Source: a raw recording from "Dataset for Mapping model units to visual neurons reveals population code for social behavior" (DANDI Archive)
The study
Lobula columnar (LC) neurons carry visual signals from the fruit fly's optic lobe to the central brain, where the axons of each type converge in one optic glomerulus. The authors ask how LC types together encode the sight of a female and guide male courtship, using behaviour with silenced types, a network model and calcium imaging.

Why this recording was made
It is one of many from five types (LC6, LC11, LC12, LC15, LC17), collected to measure responses to visual stimuli. A head-fixed male, 4-7 days old, stood on an air-supported ball; a screen on his right showed moving spots and an animated female changing size, position and rotation. The right hemisphere was imaged by single-plane two-photon microscopy of GCaMP6f (brighter with more calcium). Left: fluorescence of the axon terminals in one glomerulus. Right: smoothed rise above each pixel's 25th percentile in this clip. The clip lasts 59.7 s (200 frames, about 0.3 s apart, each averaging 15 raw frames). Sideways motion was cancelled (edges mirrored); depth motion and bleaching were not. LC type, stimulus times and scale are not recorded. The excerpt was not chosen for its content.

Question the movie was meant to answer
Does calcium in these terminals change during the session, and if so when, where and how strongly?

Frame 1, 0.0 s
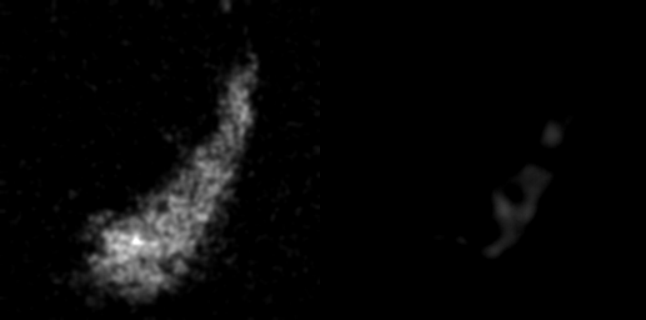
The axon terminals of one lobula columnar (LC) type fill this optic glomerulus, but how close they sit to resting calcium cannot yet be judged. Each LC neuron samples a small patch of the visual world with dendrites in the lobula, and dozens of neurons of a type send their axons to a shared glomerulus. There, spikes or graded depolarization should open voltage-gated calcium channels, driving transmitter release onto central neurons that can steer courtship. GCaMP6f reports that calcium, summed over many intermingled terminals, so single cells cannot be told apart.

The labelled terminals form a curved, tapering mass; the narrow end is probably where the axon bundle enters, and the broad end the bulk of the arbor. The brightest raw signal, in the broad end, need not mean activity, since terminal density and indicator level also set it. The rise map is nearly dark, but so is the whole unlabelled surround, which a 25th-percentile reference should leave mostly above zero. This moment therefore probably lacks a background glow that most of the clip carries, and the map understates the terminals. The faint patches along the middle and neck could be weak activity, the tail of an earlier response, or noise. The experiment asks whether spots or a moving fictive female drive calcium above this level, and whether all terminals respond together or only some.

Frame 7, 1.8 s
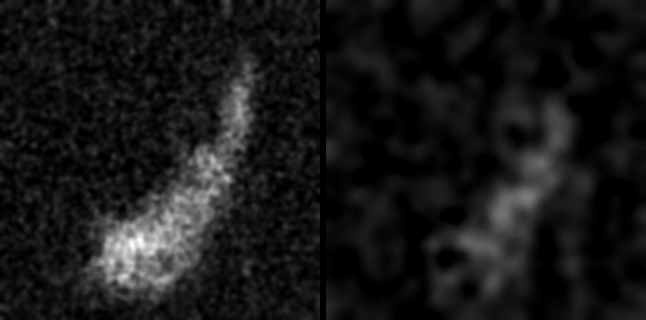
The terminals hold a steady level, and no calcium rise is established. The faint patches seen at the start are gone by 0.6 s, which fits noise or the fading tail of an earlier response.

Between 0.6 and 1.2 s, signal lifts sharply outside the glomerulus, where there are few or no labelled terminals, so that part cannot be their calcium. Light from the fly's screen leaking into the detector is a likely cause; if so, a stimulus may just have started, but its timing is not recorded. The added light is about a fifth of the apparent brightness in the middle of the glomerulus, and it reaches arbor and surround alike.

By 1.8 s the middle and neck stand above the surround on the rise map as a connected band, while the broad end gains less. Once the added light is allowed for, however, the terminals are no brighter than at the start, so the band mostly marks an unchanged arbor that the darker background had hidden. A response to the onset should add signal inside the glomerulus that the surround does not share, and none is clear within this first second of light.

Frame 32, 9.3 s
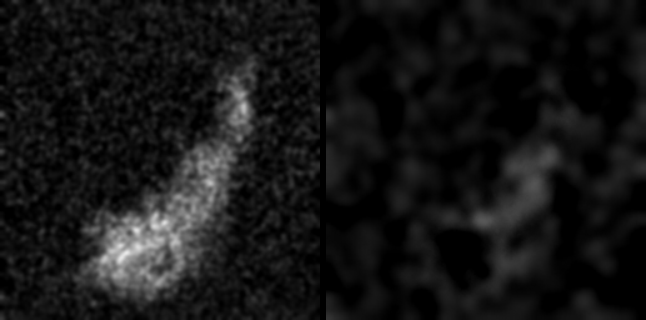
The terminals hold a weak raised band through the middle, neck and inner broad end for about five seconds. After a dip between 2.1 and 2.7 s, the band forms from 3.0 s, is established by 3.6 s and lasts until 8.4 s, when the middle is about a tenth brighter than during the dip. Its brightest patches change place between moments. It drops out at 8.7 s, returns weakly, and by 9.3 s has shrunk to a faint strip.

Such a plateau could be low, sustained calcium entry into many terminals, perhaps under visual drive, and it lasts too long for photon noise, although noise probably explains the shifting patches. Movement of the brain is at least as likely. The outer broad end dims while the rest brightens, and the mirrored edges left by cancelling sideways motion show that the brain sits slightly displaced toward the broad end, by one to two percent of the arbor's length, for much of 4.2 to 7.8 s. The earliest part of the band, at 3.3 to 3.9 s, precedes any clear displacement, which leaves some room for calcium. No strong, glomerulus-wide rise, as expected from many LC neurons driven together, has appeared yet.

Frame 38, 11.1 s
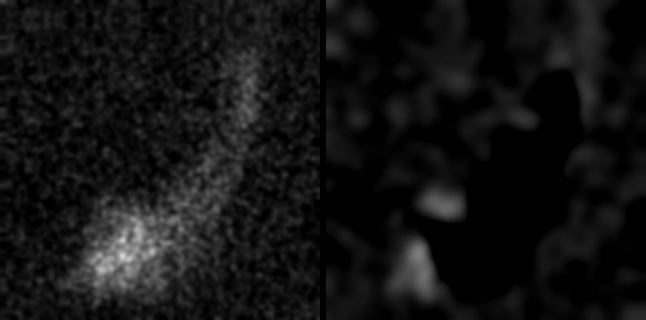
The brain most likely shifts abruptly between 10.8 and 11.1 s, carrying much of the glomerulus out of the imaging plane. The terminals dim through the neck and middle, while their outline blurs and patches brighten along the outer edge of the broad end. A fall in calcium explains this poorly: terminals already near rest have little calcium-dependent signal left to lose, and dimming inside with gain at the margin is what displaced tissue would give. Strong inhibition could lower a raised baseline, but would not redraw the outline. The fly probably moved: in head-fixed flies, leg or proboscis movements can push the brain in depth, which was not corrected, and the bright edge patches should not be read as active terminals.

Before the shift, the terminals show only weak, changing patches. The broadest, at 10.5 s, spans the middle and part of the broad end but has mostly gone 0.3 s later, so it is not a convincing response. If motion is the cause, the earlier outline and brightness should return together.

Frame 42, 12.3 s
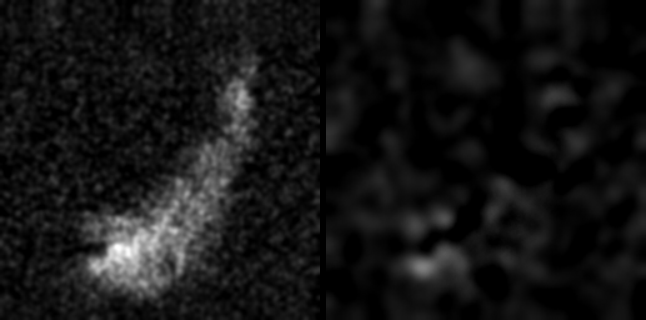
The brain goes further out of place and then swings back, which supports motion rather than a fall in calcium. At 11.4 and 11.7 s the neck and middle nearly vanish, while the broad end is reduced to a small clump and a thin streak, probably a different slice through the same arbor. By 12.0 s most of the glomerulus is back, and by 12.3 s its curved outline, neck and brightness have returned together, as the motion reading predicted. Calcium could rise again this fast, but it would not reshape the arbor and then restore it. The fly probably made a brief movement lasting about a second; its cause cannot be seen.

The recovered terminals look near rest: the rise map is faint except for small patches in the broad end. A compact bright core there at 12.3 s may be local calcium entry, but dense terminals settling at a slightly different depth would look the same. If calcium drives it, it should change while the outline holds still.

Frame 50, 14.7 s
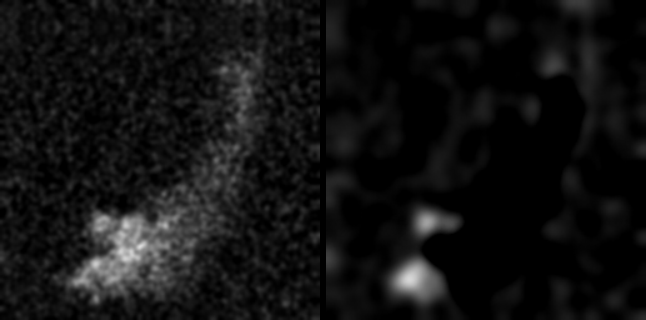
The brain probably slips out of the imaging plane again between 13.8 and 14.4 s, in much the same way as near 11 s. The neck and middle dim together while the broad end spreads outward into a ragged margin, and the two strong patches on the rise map sit on that outer edge. Displaced arbor explains this better than calcium, which would not reshape the terminals. The repeat after about three seconds suggests the fly is making recurrent movements, perhaps of the legs or proboscis.

Before this, the terminals may show weak calcium entry. At 13.2 and 13.5 s a low rise spans the broad end and middle, clearly above the surround, then retreats to the middle by 13.8 s. A small unlabelled gap in the broad end holds its place throughout, so the plane was fairly steady. The rise is still small and brief, so a slight depth change or noise remains possible. The 12.3 s core faded within one frame, so it was probably tissue settling.

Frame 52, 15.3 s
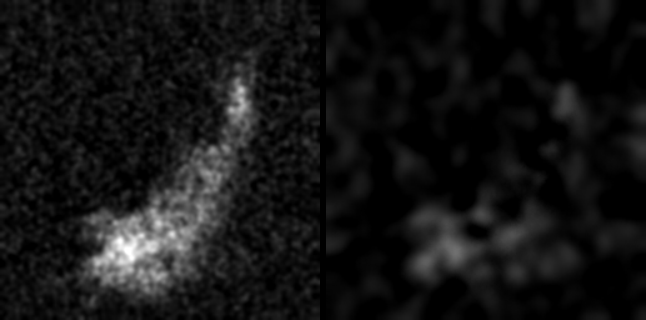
The brain swings back into the imaging plane, ending the second displacement much as the first one ended. At 15.0 s the two patches on the outer margin of the broad end weaken while the middle and neck partly brighten. By 15.3 s those patches have dissolved and the curved outline, narrow neck and brightness have returned together. This joint recovery again favours movement of the fly over a real fall and rise of calcium, and both displacements lasted about a second.

The recovered terminals carry a low, patchy rise across the broad end and into the adjoining middle, with a small spot in the neck, while most of the middle stays dark. That may be weak calcium entry, perhaps visually driven or linked to the movement. However, the 12.3 s core also appeared just after the brain returned and vanished at once, so incomplete settling in depth is at least as likely. Calcium would be favoured if the rise grows or spreads while the outline stays fixed.

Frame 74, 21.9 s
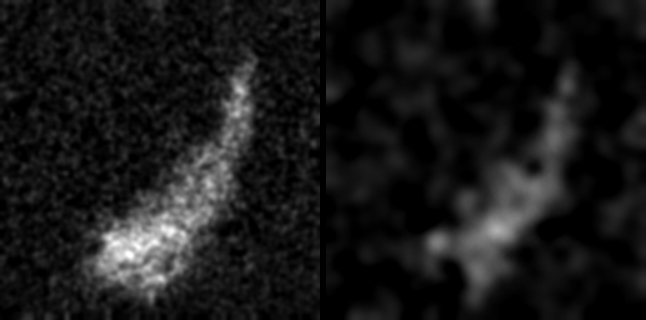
The terminals may be starting a shared calcium rise at 21.9 s, the most extensive so far. It runs as one band through the neck, the middle and the inner part of the broad end, and clearly exceeds the surround, whereas at 20.7 s the glomerulus was nearly at rest. The curved outline stays intact, so calcium entering many terminals together, perhaps through visual drive, is plausible. Still, the raw gain is modest and most of the outer broad end does not join, so a small depth shift that favours the middle could also do this. Calcium would be favoured if the band strengthens or decays smoothly with the outline fixed.

Earlier, the 15.3 s rise shrinks to a weak rim by 16.5 s, which favours settling. A patchy rise in the middle at 17.4 s does not last. At 18.6 s the middle dims while the outer broad end gains, probably a third, milder displacement, largely reversed by 19.8 s.

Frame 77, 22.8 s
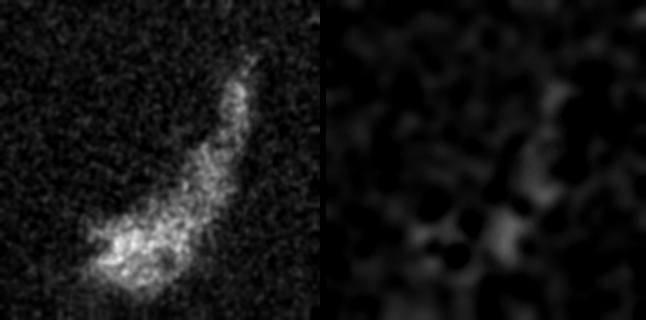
The terminals let the possible calcium rise end within about a second, but a moving brain now explains much of it. The band lasts through 22.2 and 22.5 s, too long for frame-to-frame noise. It strengthens a little in the middle at 22.2 s, while the inner broad end eases and the outer broad end dims step by step, then falls to weak remnants by 22.8 s. If calcium caused it, the terminals probably received a short input and then cleared the calcium by pumping and buffering; a fade of several hundred milliseconds also suits GCaMP6f.

The test I set is only partly met. The curved outline survives, unlike in the large displacements, but the mirrored edges left by motion correction show the brain sliding toward the broad end, by about one percent of the arbor's length at 21.9 s and two percent at 22.5 s. As it does so the middle gains and the outer broad end loses, the trade expected if a tilted arbor moves through the imaging plane. At 21.9 s, by contrast, the outer broad end had not yet dimmed, so that moment remains the better calcium candidate. The response stays weak and unconfirmed, with no sustained drive of the whole glomerulus.

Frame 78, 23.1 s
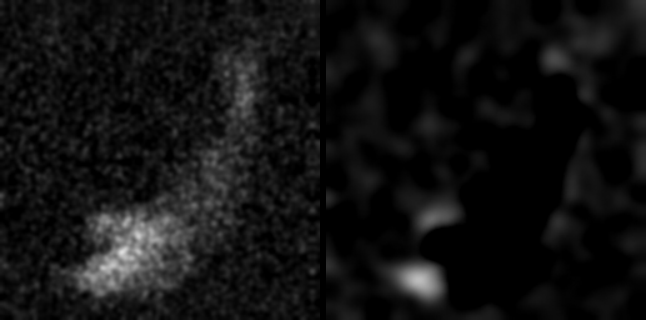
The brain most likely jumps out of the imaging plane again within a single 0.3 s step, the third large displacement after those near 11 and 14 s. The neck and middle fade together, and nearly the whole glomerulus drops below its reference level. The two patches that gain sit on the outer margin of the broad end, as in the 14 s event. The small unlabelled gap in the broad end, distinct at 22.8 s, also disappears, so a different slice of the arbor is probably in view. Falling calcium would not move the arbor's edge outward or erase that gap, so these patches should not be read as active terminals.

The fly has probably moved again, and the uneven spacing of these events suggests sporadic movement rather than a fixed rhythm. Coming just after the fading band of 21.9–22.5 s, this jump weakens the calcium reading of that band, because the brain may already have been drifting in depth. If the pattern holds, outline and brightness should return together within about a second.

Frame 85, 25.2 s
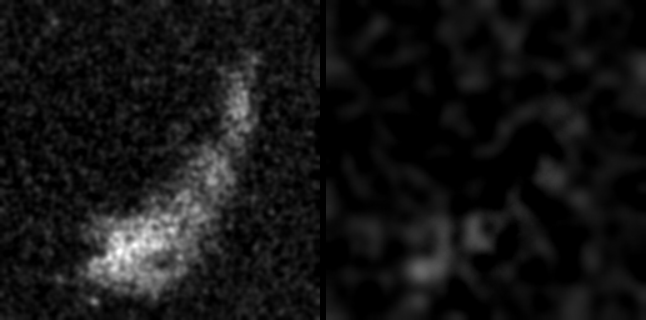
The brain goes slightly further out of the imaging plane and then slides back, so the third displacement ends as predicted, though more slowly. At 23.4 s the middle fades further and the broad end narrows to a forked remnant, with its two marginal patches at their strongest. From 23.7 s the return is gradual: the patches weaken and draw closer together, while the middle, neck and small unlabelled gap begin to reappear by 24.0 s. The curved outline and brightness are largely restored by 24.6 s. The fly probably moved quickly and relaxed slowly over about 1.5 s, although the movement itself is not visible.

The terminals then sit near resting calcium, with only weak, changing patches in the broad end at 24.9 and 25.2 s, probably noise or settling. The sampled return does not recreate the band of 21.9–22.5 s, which slightly favours calcium for that band, but the brain may have passed through different depths.

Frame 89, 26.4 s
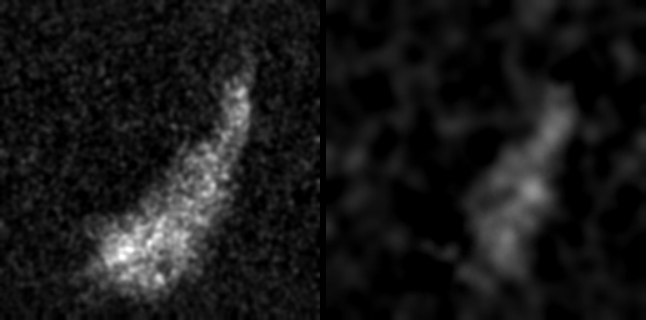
The terminals may be starting another shared calcium rise, over about 0.6 s. They are near rest at 25.5 s, with only a weak patch in the broad end that does not persist. Separate patches appear in the middle and neck at 25.8 s, link into a faint band by 26.1 s, and form a stronger continuous band through the neck, middle and inner broad end at 26.4 s. The surround hardly rises with it, so stray light is unlikely. Stepwise growth suits calcium accumulating in many terminals, perhaps under visual drive.

The band closely resembles those of 3.6–8.4 and 21.9 s, which could mean that the same terminals are responding again. However, the outer broad end again dims as the band forms and its edge draws inward, while the far end of the neck dims and the middle widens. The brain has therefore probably shifted somewhat in depth, although it shows no clear sideways movement yet, and a recurring tilt could produce the same band each time. Calcium would be favoured if the band outlasts a return of the original outline.

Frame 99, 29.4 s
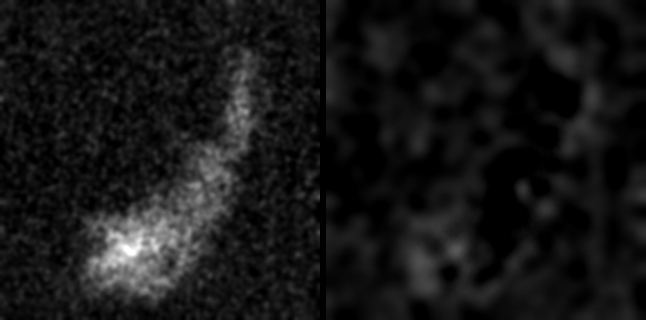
The brain is probably rocking gently in depth, so the band at 26.4 s now looks less like a calcium response. That band did not last: by 27.0 s it has broken into weak patches, while the far end of the neck shows again. It partly re-forms at 27.3 s, is strongest at 27.9 s, breaks up at 28.5 s, and returns at 28.8 s. When it is strong, the outer broad end again stays out.

At 29.4 s the balance reverses. The middle falls to or below its reference level and the neck dims, while the broad end blurs and gains a bright core, much like the mild displacement at 18.6 s. A tilting plane explains this trade between regions more simply than calcium does.

Repeated brief inputs to the same terminals remain possible, since GCaMP6f could partly follow them and the surround does not rise in step. If so, the calcium signal is small, mixed with movement, and not sustained.

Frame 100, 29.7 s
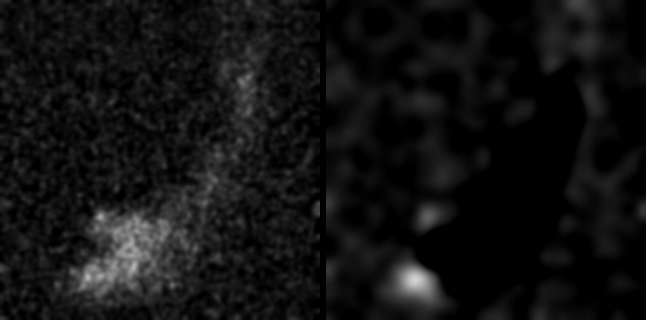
The brain most likely jumps out of the imaging plane between 29.4 and 29.7 s, the fourth large displacement. The terminals of the middle and neck fade almost to background, and the broad end loses its bright core and shrinks to a forked remnant, much as at 23.4 s. Nearly the whole glomerulus falls below its reference level, while the two patches that gain lie on the broad end's outer margin, where the arbor now reaches past its usual edge. Calcium clearance could dim terminals but would not push their outline outward, so those patches are probably displaced arbor rather than active terminals.

The 29.4 s state, which I read as gentle rocking, may instead have been the first part of this movement, because the middle was already dimming. The bright core seen then is also better explained by shifting tissue than by calcium. The gaps between displacements, about 3, 9 and 6.5 s, still suggest sporadic fly movements. Outline and brightness should return together within one to two seconds.

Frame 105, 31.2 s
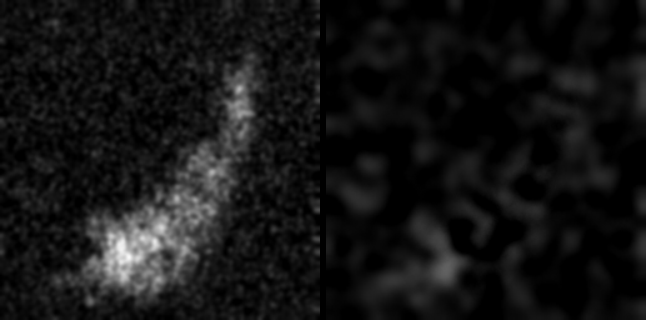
The brain slides back into the imaging plane over about 1.2 s, so the fourth displacement ends as predicted. It is furthest out at 30.0 s, when the middle of the glomerulus is almost lost and the broad end is a forked remnant. The middle and neck begin to reappear at 30.3 s as the two marginal patches weaken, and the curved outline and brightness are largely restored by 30.9 s. As in the third event, the exit was abrupt and the return slower, which suggests a quick movement followed by relaxation.

At 30.6 s the broad end already has a bright core while the middle is still below its reference level, much as at 29.4 s. This supports reading 29.4 s as the brain passing through an intermediate depth on its way out.

By 31.2 s the terminals are probably near resting calcium. Only a weak patch remains in the broad end, probably from settling, and no shared band follows the movement.

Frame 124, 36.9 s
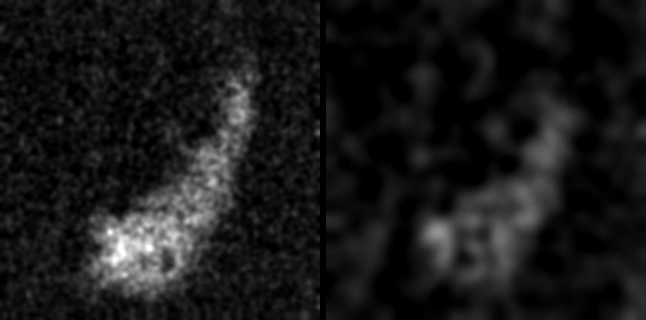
The terminals may be entering another shared calcium rise at 36.9 s, and this one is harder to dismiss as tilt. From 31.2 to 35.1 s they show only weak, shifting patches in the broad end, while the middle sits at or below its reference level, lowest near 33.6–33.9 s. The brain was therefore probably resting slightly off plane rather than fully settled, as I assumed at 31.2 s, and it also slid sideways by about two percent of the arbor's length near 34 s.

From 35.7 s the rise reaches the inner broad end and adjoining middle, and by 36.9 s it forms a continuous band into the neck. Unlike the bands of 22.2–22.5 and 26.4 s, it includes a strong patch in the broad end, whose outer part stays bright, so the regions gain together instead of trading brightness. That suits calcium entering many terminals.

The brain has also moved about one percent of the arbor's length toward the broad end since 35.4 s, a position in which the middle usually looks brighter, so part of the gain is probably movement. Calcium would be favoured if the signal now rises or falls while the brain's position and the small unlabelled gap stay fixed.

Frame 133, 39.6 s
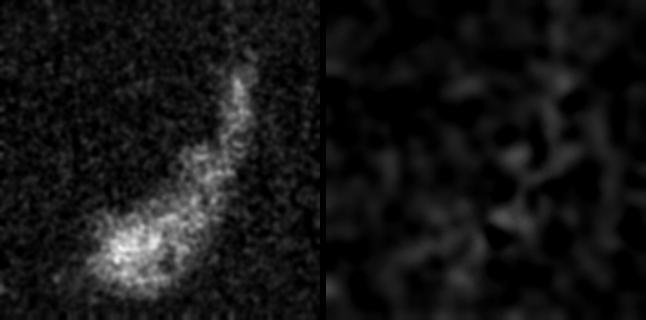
A subset of terminals most likely takes up calcium here, in the clearest event so far. The 36.9 s band sharpens by 37.2 s into a chain of bright, bead-like patches along the concave side of the broad end and middle, with separate spots near the opposite margin. The broad end as a whole peaks at 37.5 s. From 37.2 to 37.8 s the most responsive tenth of the arbor is 35 to 41 percent above its level before and after, while the rest gains only about 6 to 12 percent. The surround does not change.

The test I set is largely met. The small unlabelled gap stays in place through the peak and the brain's sideways position is nearly constant from 36.3 to 38.4 s, while the signal rises and falls. The outer and inner broad end gain together with the middle, whereas depth movement has made them trade brightness. The prong and ridge at 37.8 s are therefore probably active axon branches and boutons brightening against their neighbours, although a brief shift in depth alone cannot be excluded.

The bright terminals fall to about 12 percent by 38.4 s and to baseline by 39.3 s, a fade that suits calcium clearance and GCaMP6f. A shared visual input or one linked to movement could have driven them, but the stimulus is not known.

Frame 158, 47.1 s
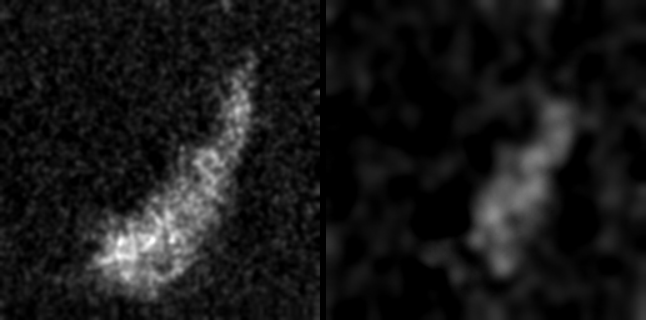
The terminals show another weak band, but it arrives together with a movement of the brain, so calcium is not the simplest reading. They sit near their low level through 45.3 s, with only faint patches that change place. The middle then brightens within about 0.3 s at 45.6 s, by roughly a sixth of its level during 40–45 s. The band joins neck, middle and inner broad end from 45.9 s. It fluctuates rather than building steadily, and is fullest in this interval at 47.1 s. The surround stays low.

From 45.9 s the mirrored edges left by motion correction show the brain displaced toward the broad end, by two to three percent of the arbor's length, and it stays there. The outer broad end dims slightly as its margin draws in. This is the same pairing as in the earlier bands: the middle and neck look brighter whenever the brain sits on this side of its usual position, so a slow tilt or change in depth probably brings denser arbor into the plane. Many LC neurons receiving sustained input could add calcium on top, and movement that itself accompanies neural activity could also produce both together.

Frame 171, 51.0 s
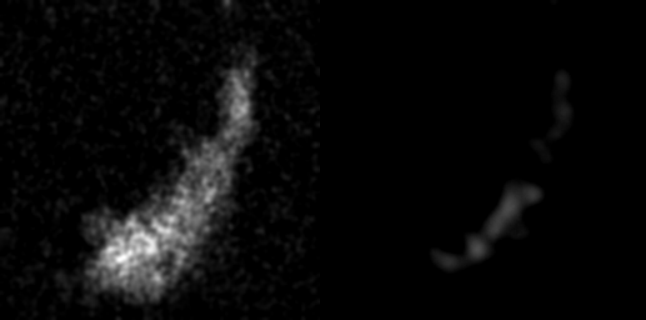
The terminals keep a weak band for most of this interval, and it probably lasts because the brain stays displaced. The band seen at 47.1 s breaks into changing patches, refills more diffusely at 49.8 s and shrinks to scattered remnants by 50.4 s. Over the same time the brain remains two to three percent of the arbor's length toward the broad end, then starts to return by 50.4 s. The fuller look of the broad end at 49.8 s therefore says little for calcium.

Between 50.4 and 51.3 s the surround darkens, probably as the screen's stray light fades; about half is gone at 50.7 s and four fifths by 51.0 s. This mirrors the lift near 1 s and suggests the stimulus ran between those times. Because the reference level includes that light, the map understates the terminals while it fades. At 50.7 s a solid band through neck, middle and inner broad end nevertheless stands well above reference, and after allowing for the lost light the middle is about a fifth brighter than 0.3 s earlier. A brief calcium response as the light falls would explain this, but it rests on one moment, and the brain is still displaced. By 51.0 s only a thin strip remains above reference, and the middle is back near its earlier level.

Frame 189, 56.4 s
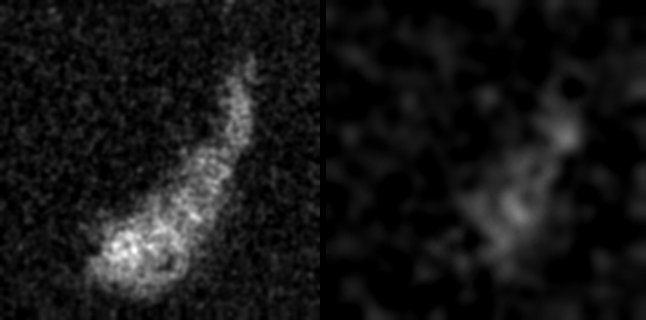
The terminals show no clear response while the screen is dark or when its light returns, and only later begin another weak band. The stray light is fully gone by 51.3 s and stays off until 52.2 s. Allowing for that loss, the arbor as a whole keeps its ordinary brightness through the dark, so the nearly black rise map does not mean that calcium fell. Only branched patches in the broad end stay above reference, strongest at 51.6 and 51.9 s, while the middle dims somewhat and the broad end's margin looks notched, which suggests a changed depth more than calcium. The surround lifts again at 52.5 s and is restored by 52.8 s, probably because a new stimulus began after a gap of about two seconds.

Through 54.6 s the terminals carry only weak patches that change place and barely exceed the surround, which argues against a strong, sustained onset response. From 55.5 s a band forms through the neck and middle, and it is broader by 56.4 s. Calcium entering many terminals could do this, but from 55.8 s the brain again slides toward the broad end by one to two percent of the arbor's length, as with most earlier bands, so a recurring movement in depth is the more likely cause.

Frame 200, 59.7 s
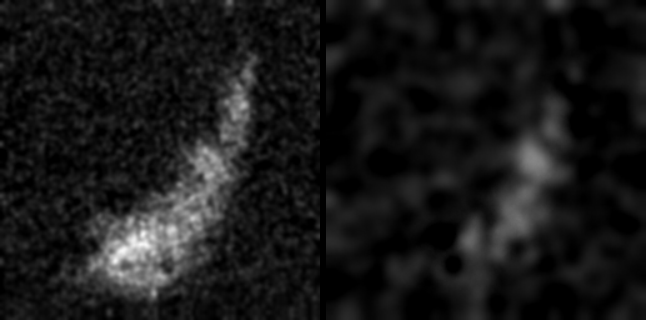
The terminals hold a weak band for about four seconds, from 55.5 s to the end, much as they did at 3.6–8.4 and 45.6–49.8 s. It stays through the neck, middle and inner broad end, is strong near 57.0 and 58.2 s, and is patchier by 59.7 s, while the surround stays low. The middle is about a fifth brighter than at 54 s. Bleaching would lower the signal, so it cannot explain a late rise.

The brain stays displaced toward the broad end, by about two percent of the arbor's length, from 56.4 s to the end. A steady shift of this kind can hold a band for seconds, so its persistence is not evidence for calcium. The outer broad end again does not share the gain. Low, repeated calcium entry into many terminals, perhaps visually driven, could still contribute.

Over the minute, the largest changes were movement of the brain, and the weak bands mostly followed its position. The best calcium candidate is the event at 37.2–38.1 s, when a subset of terminals in the broad end and adjoining middle brightened while the brain held still. It cannot be tied to a stimulus without its timing.

